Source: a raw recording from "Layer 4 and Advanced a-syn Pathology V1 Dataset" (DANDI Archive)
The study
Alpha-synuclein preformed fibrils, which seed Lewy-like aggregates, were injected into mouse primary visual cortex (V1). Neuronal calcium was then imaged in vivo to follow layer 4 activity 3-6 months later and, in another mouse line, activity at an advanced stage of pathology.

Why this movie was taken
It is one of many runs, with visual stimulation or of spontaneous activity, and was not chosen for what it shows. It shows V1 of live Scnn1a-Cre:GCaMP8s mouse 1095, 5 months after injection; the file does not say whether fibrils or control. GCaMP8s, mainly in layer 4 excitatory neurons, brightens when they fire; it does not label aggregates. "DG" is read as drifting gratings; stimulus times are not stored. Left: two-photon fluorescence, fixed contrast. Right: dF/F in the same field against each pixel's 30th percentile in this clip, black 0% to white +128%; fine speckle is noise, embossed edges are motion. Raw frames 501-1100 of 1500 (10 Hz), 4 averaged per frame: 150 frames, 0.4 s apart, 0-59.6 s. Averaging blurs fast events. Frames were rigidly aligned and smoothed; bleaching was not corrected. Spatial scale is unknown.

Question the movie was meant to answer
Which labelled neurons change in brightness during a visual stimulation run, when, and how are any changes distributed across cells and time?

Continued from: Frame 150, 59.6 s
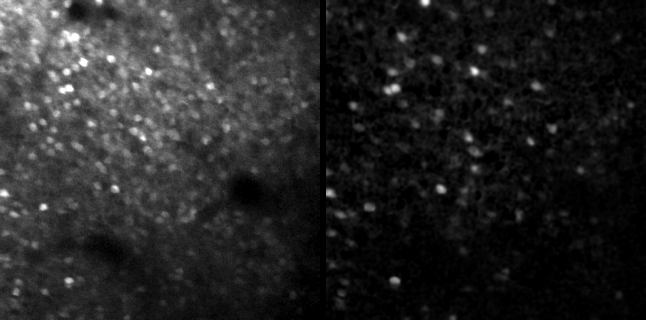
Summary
Layer 4 excitatory neurons in V1 receive visual input from the thalamus, and GCaMP8s reports the calcium that enters when they fire. Here, a brief shared signal recurs while individual neurons keep their own timing. Neuropil, probably pooled dendrites, axons and out-of-focus cells, rises near 0.8, 4.8, 8.8, 13 and 16.4 s, then roughly every 4 s to the end, usually for 1-3 s. Rises at 18.0, 39.2 and 47.6 s break strict timing, and movement or focus shift probably contributes to several. Each wave recruits a different scattered set: a central trio and a distant neuron at 33.6 s, many cells at 48.0 s. Between waves, as at 14.8 and 51.2 s, other neurons stay active or brighten as neuropil falls. Most somatic signals last a few seconds or less, but several neurons stay bright for 11-14 s: one at the labelled edge (8.0-20.0 s), one far from the densely labelled side (19.2-30.4 s), one at the field's edge (40.0-52.8 s) and one above the large vessel (40.4-54.4 s), which falls and then fires again at 56.4 s.

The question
The movie answers this partly. It shows which neurons change and when: of about 360 detectable somata, a median of 13 are clearly above baseline at any moment, though over 150 are at some point. About 18 are active in the wave part of the 4 s cycle against 11 in the lull, and new activations cluster in the rising part. Responses occur on the densely labelled side, centrally and in weakly labelled tissue, where dim signal may hide others. The same 4 s rhythm appears in three other grating runs, including one from this mouse, but not in this mouse's spontaneous run a month later. That makes timed visual drive likely and arousal alone an unlikely cause of the rhythm. Without stimulus times I still cannot assign responses to stimuli or measure tuning. With treatment unknown, synuclein effects cannot be judged.

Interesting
1. Some neurons outlast shared drive by seconds, notably the one above the large vessel (about 14 s). Its signal later halves within 0.8 s and returns within 0.4 s, so sustained spiking, perhaps from recurrent excitation or weak inhibition, is likelier than slow calcium clearance. Runs of 8 s or more are about as common among strongly active cells in the spontaneous run, so they need no grating. I am sure of the persistence, unsure of the cause. Targeted electrical recording would confirm the spiking; blinded comparison of fibril and control mice would test pathology.

2. Certain neurons brighten as neuropil falls, for example at 2.4, 40.4 and 55.2 s. They may respond to stimulus offset or late grating phases, or fire independently. I am moderately sure of the timing, unsure of the meaning. Varying grating duration with recorded onsets would show whether peaks follow the offset.

3. Touching or adjacent neurons sometimes swap dominance (7.2, 20.4, 36.8, 52.0 s), suggesting different tuning or local competition. I am fairly sure they differ, since a shared focus shift would not easily do this, but not that they interact. Randomised repeated directions would test tuning; single-cell optogenetic stimulation would test interaction.

